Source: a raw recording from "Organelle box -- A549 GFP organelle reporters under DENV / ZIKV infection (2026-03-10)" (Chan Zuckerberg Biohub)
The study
Live human lung adenocarcinoma cells (A549), each well carrying one GFP-tagged organelle marker, were imaged in 3D on a spinning-disk confocal every 6 h in two uninfected wells, a dengue-virus well and a Zika-virus well. The collection lets each marker be compared across these conditions.

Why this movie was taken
It is one field of uninfected control well A4, one of 31 uninfected fields (wells A4 and B4) with this marker. Left panel: GFP-tagged SLC3A2, a plasma membrane marker, as a maximum projection that may not span the whole cell depth, shown with gamma 0.7 and fixed contrast; the brightest parts can saturate. Right panel: label-free phase of the same field, one plane, reconstructed from brightfield. Scale 0.353 µm per pixel. There are only 4 frames, at 0, 6, 12 and 18 h after the first frame; cells can move, divide or detach unseen between them. Bleaching, drift and focus are not corrected. Fields of one well may overlap and are not independent replicates. The field was not chosen for what it shows and may be uneventful.

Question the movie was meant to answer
Without virus, what do the cells' number, shape, arrangement and SLC3A2 signal look like at each time point, as a baseline for the infected wells?

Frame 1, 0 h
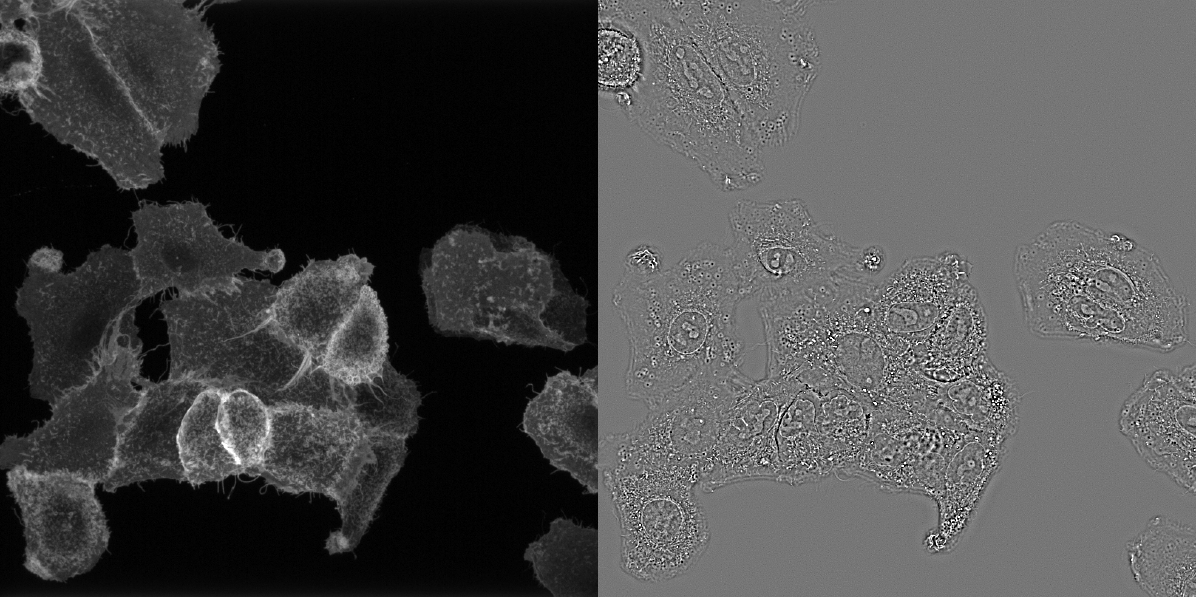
These A549 cells are an epithelial line that grows as flat, motile islands. SLC3A2 (CD98 heavy chain) is a single-pass glycoprotein that, in other work, carries amino-acid transporters such as LAT1 and xCT to the plasma membrane and also binds β-integrins, linking nutrient uptake to adhesion. Its GFP tag here outlines the cell surface. Flaviviruses remodel host membranes, so this uninfected field supplies the baseline: how normal growth and movement alone change cell number, shape and surface signal over 18 h.

At the start the culture is sparse. One island of roughly a dozen cells holds together beside open substrate, with a spread pair and a few separate cells around it. SLC3A2 marks short dorsal protrusions, probably microvilli, and fine filopodia or retraction fibres at free edges, with a bright seam where the upper pair meet. Some cells end in narrow, knob-tipped extensions, perhaps retracting tails. Compact cells look brighter than flat ones, probably partly because tall, folded membrane adds signal in projection, so expression need not differ. Phase shows nuclei with nucleoli in most cells, consistent with interphase. A rounded cell beside the upper pair could be mitotic or detaching, and the isolated cell's two nuclei could mean binucleation or two overlapping cells.

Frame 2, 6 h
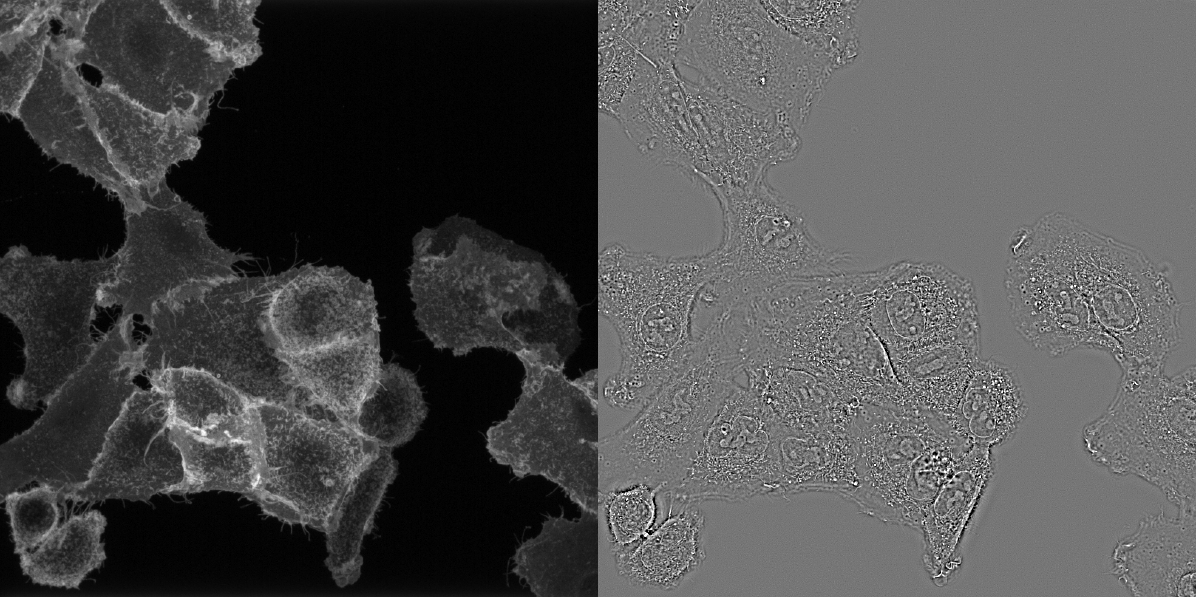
The culture is consolidating: cells spread into gaps and join neighbours, and division probably adds cells. The upper group and the island are now linked by the cell between them, whose knob-tipped extension has given way to a corner fringed with fine fibres. The large hole beside it has shrunk to small gaps crossed by SLC3A2-marked filopodia or retraction fibres. The bright, compact pair in the island has flattened, and its bright border has reoriented and become ragged, as expected if they were recent daughters respreading; their signal dims probably because membrane unfolds, not because SLC3A2 is lost.

At the lower corner, one single-nucleus cell has been replaced by two compact, touching cells, probably daughters, though the division went unseen. The upper group has gained cells by division or entry, and its rounded cell is no longer identifiable. The two-nucleus cell, now touching its lower neighbour, keeps stepped SLC3A2 brightness, which slightly favours two overlapping cells.

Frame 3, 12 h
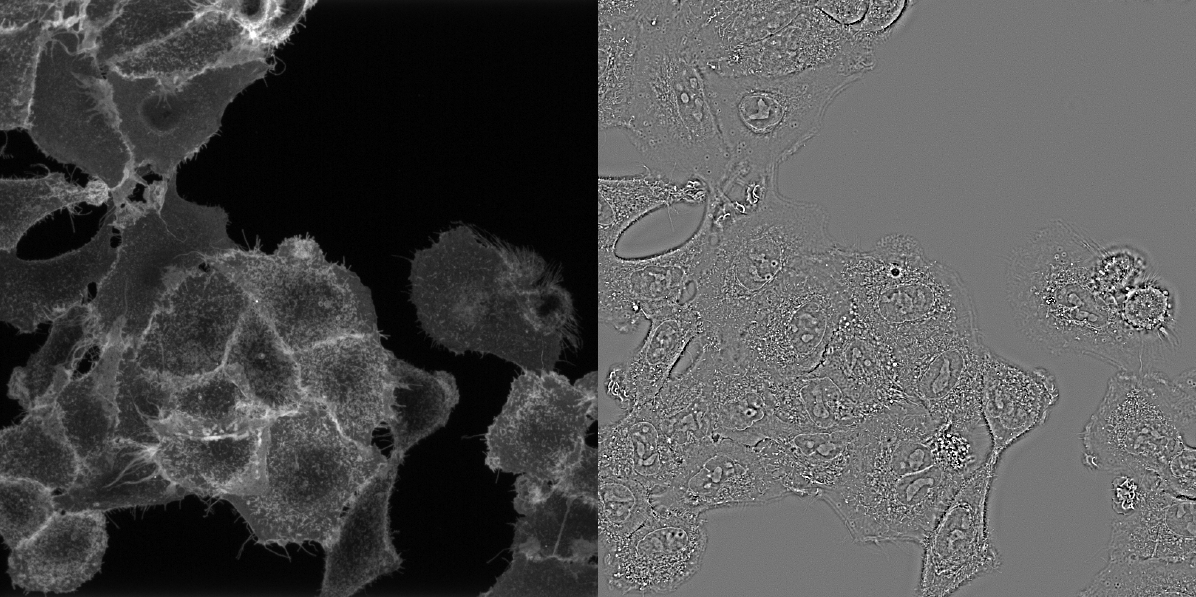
The island is becoming a denser epithelial patch, as division and probably inward movement pack more cells along longer shared borders. Where one broad, elongated cell lay on its left flank, several smaller cells now sit, and the compact lower pair has spread and joined them. Much of the ragged seam in the island has narrowed into a tight SLC3A2 line, consistent with a maturing contact, though bright folds persist at its end; broad, even bands beside it are probably overlapping lamellae, which stack two membranes. The open edge is also being enclosed: an elongated cell has come in from outside the field and touches the bridge with its tip, walling off an oval remnant of substrate that was bare at 6 h. This gap therefore reflects incomplete closure, and no contact need have come apart to make it.

The two-nucleus cell now appears as a flat, single-nucleus cell beside two rounded, granular bodies and a fan of SLC3A2-marked fibres. This favours two overlapping cells, one having rounded up and probably divided, although blebbing death is possible. The bodies' weak SLC3A2 may mean they rise beyond the projected depth. Two more rounded cells touch at the free edge of the upper group, cut by the field border; they too could be a dividing pair. Elsewhere SLC3A2 still marks borders and microvillus-like texture, with no obvious shift inward.

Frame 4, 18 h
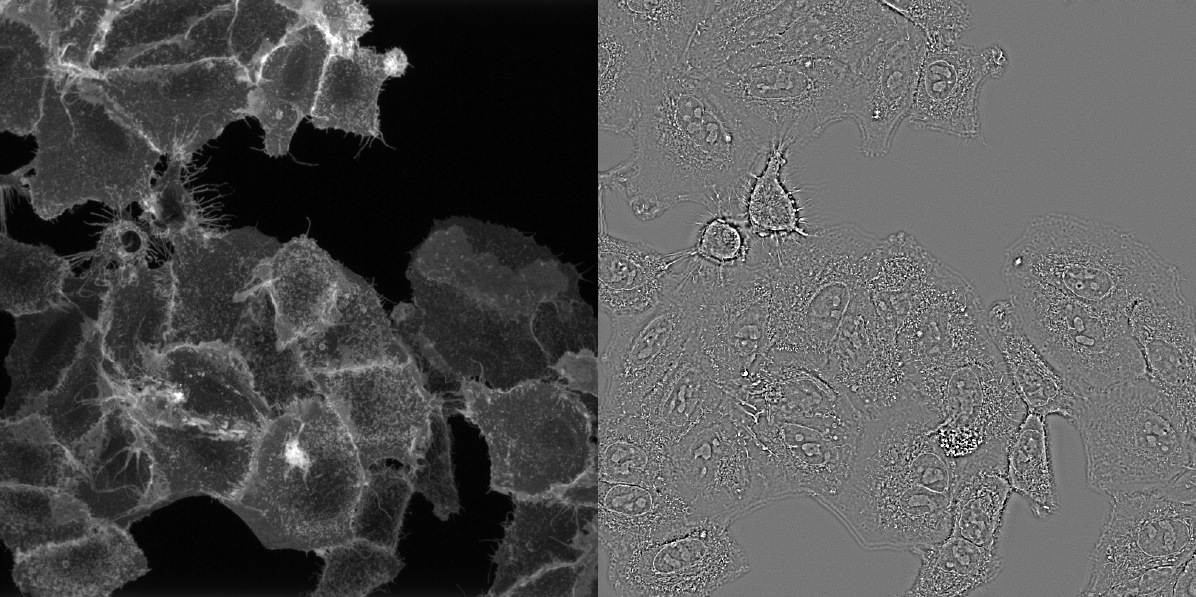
The patch keeps filling by division and spreading while its cells pull on and climb over one another. On the island's outer flank, two spindle-shaped cells with one visible nucleus each have been replaced by four smaller cells, each with its own nucleus, in two adjoining pairs; new SLC3A2 borders run between the partners. Two divisions along the free edge explain this best, though neither was seen. Beside the two-nucleus cell's flat remnant, both rounded bodies are gone and flat, nucleated cells occupy the site, three nuclei in all. This favours division with daughters respreading over blebbing death, although incoming neighbours could contribute. SLC3A2-marked fibres and a thin flank cell now span part of the gap to the island.

At the bridge, a round cell and a teardrop-shaped one have appeared amid retraction fibres, and the elongated cell that framed the oval gap is gone from its place. They may be recent daughters, or cells contracting or detaching; in other work both mitotic and detaching cells leave such fibres (PMC10165398), so the fibres do not decide. The round cell's dark centre probably means its top lies beyond the projection.

Within the island, a textured cell extends folded lamellae over its neighbours, and the once tight seam has broken into bright streaks and folds, so that contact has not simply matured. One cell has a new bright SLC3A2 cluster, either folded surface membrane or an internal pool. Otherwise SLC3A2 remains on borders and surface protrusions: the uninfected baseline includes rounding, overlap and isolated bright patches.

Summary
A549 cells grow as flat, motile islands. SLC3A2 marks their surface, and in other work it supports amino-acid transport and integrin adhesion. At 0 h, about 20 cells, some cut by the field edge, formed one island, an upper group and scattered neighbours. By 6 h the upper group had joined the island and compact cells had respread. Two touching cells replaced one at the lower corner, probably after division. By 12 h the left flank held more, smaller cells along longer shared borders, an incoming cell had enclosed a remnant of bare substrate, and two rounded bodies stood beside an isolated flat cell. By 18 h nucleated flat cells occupied that site, favouring division and respreading, and four cells had replaced two on the island's outer flank. Between 35 and 40 cells were then visible, though a round and a teardrop-shaped cell stood on retraction fibres at the bridge. That rise is somewhat faster than the 21 h mean interval between mitoses measured for A549 elsewhere (PMC4964947) would give, so entry from outside probably adds to division. Throughout, SLC3A2 stayed mainly on borders, protrusions and folded surface, so its brightness largely followed cell shape.

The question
Partly answered. All four frames show a healthy-looking baseline: cell number rises from about 20 to between 35 and 40, and cells cover about 50, 57, 65 and 75% of the field at 0, 6, 12 and 18 h. Scattered groups (0 h) become linked (6 h), pack more densely (12 h) and nearly close their gaps (18 h). Cells range from broad and flat to compact, with rounded cells at 0, 12 and 18 h. SLC3A2 remains mostly peripheral, brightest on compact pairs at 0 h, along ragged seams at 6 h, near rounded cells at the upper edge at 12 h and in isolated patches at 18 h. Typical signal within cells does not fall, so bleaching is not evident. Counts are approximate because cells overlap and cross the field edges. Divisions and deaths fall between frames, and projection, saturation and gamma prevent firm claims about SLC3A2 amount. One field cannot show well-to-well variation.

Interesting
1. At 18 h the bright SLC3A2 cluster lies near two nuclei within one apparent cell outline; two nuclei also lie there at 12 h and probably at 6 h. It could be a Golgi or recycling-endosome pool in a binucleate cell, or folded surface membrane. Binucleation is moderately likely; the pool is uncertain. Optical sections, antibody labelling of surface SLC3A2 without permeabilization, and Golgi and Rab11 markers would separate these.

2. Near that cell, phase shows a dense granular cluster at all four times, loose at 0 h and compact by 12 h, without matching bright SLC3A2. It could be lysosomes, lipid droplets, lamellar bodies (A549 derives from type II-like cells) or an engulfed dead cell. Its persistence is fairly sure, its identity unknown. LysoTracker, lipid dyes, ABCA3 and DNA staining would help.

3. Cells seem to overlap repeatedly, with stepped SLC3A2 brightness at 0, 6 and 18 h, suggesting weak contact inhibition. Overlap is fairly likely, its cause a guess. Mosaic membrane labelling, z-stacks and E-cadherin perturbation, imaged every few minutes, would test it.

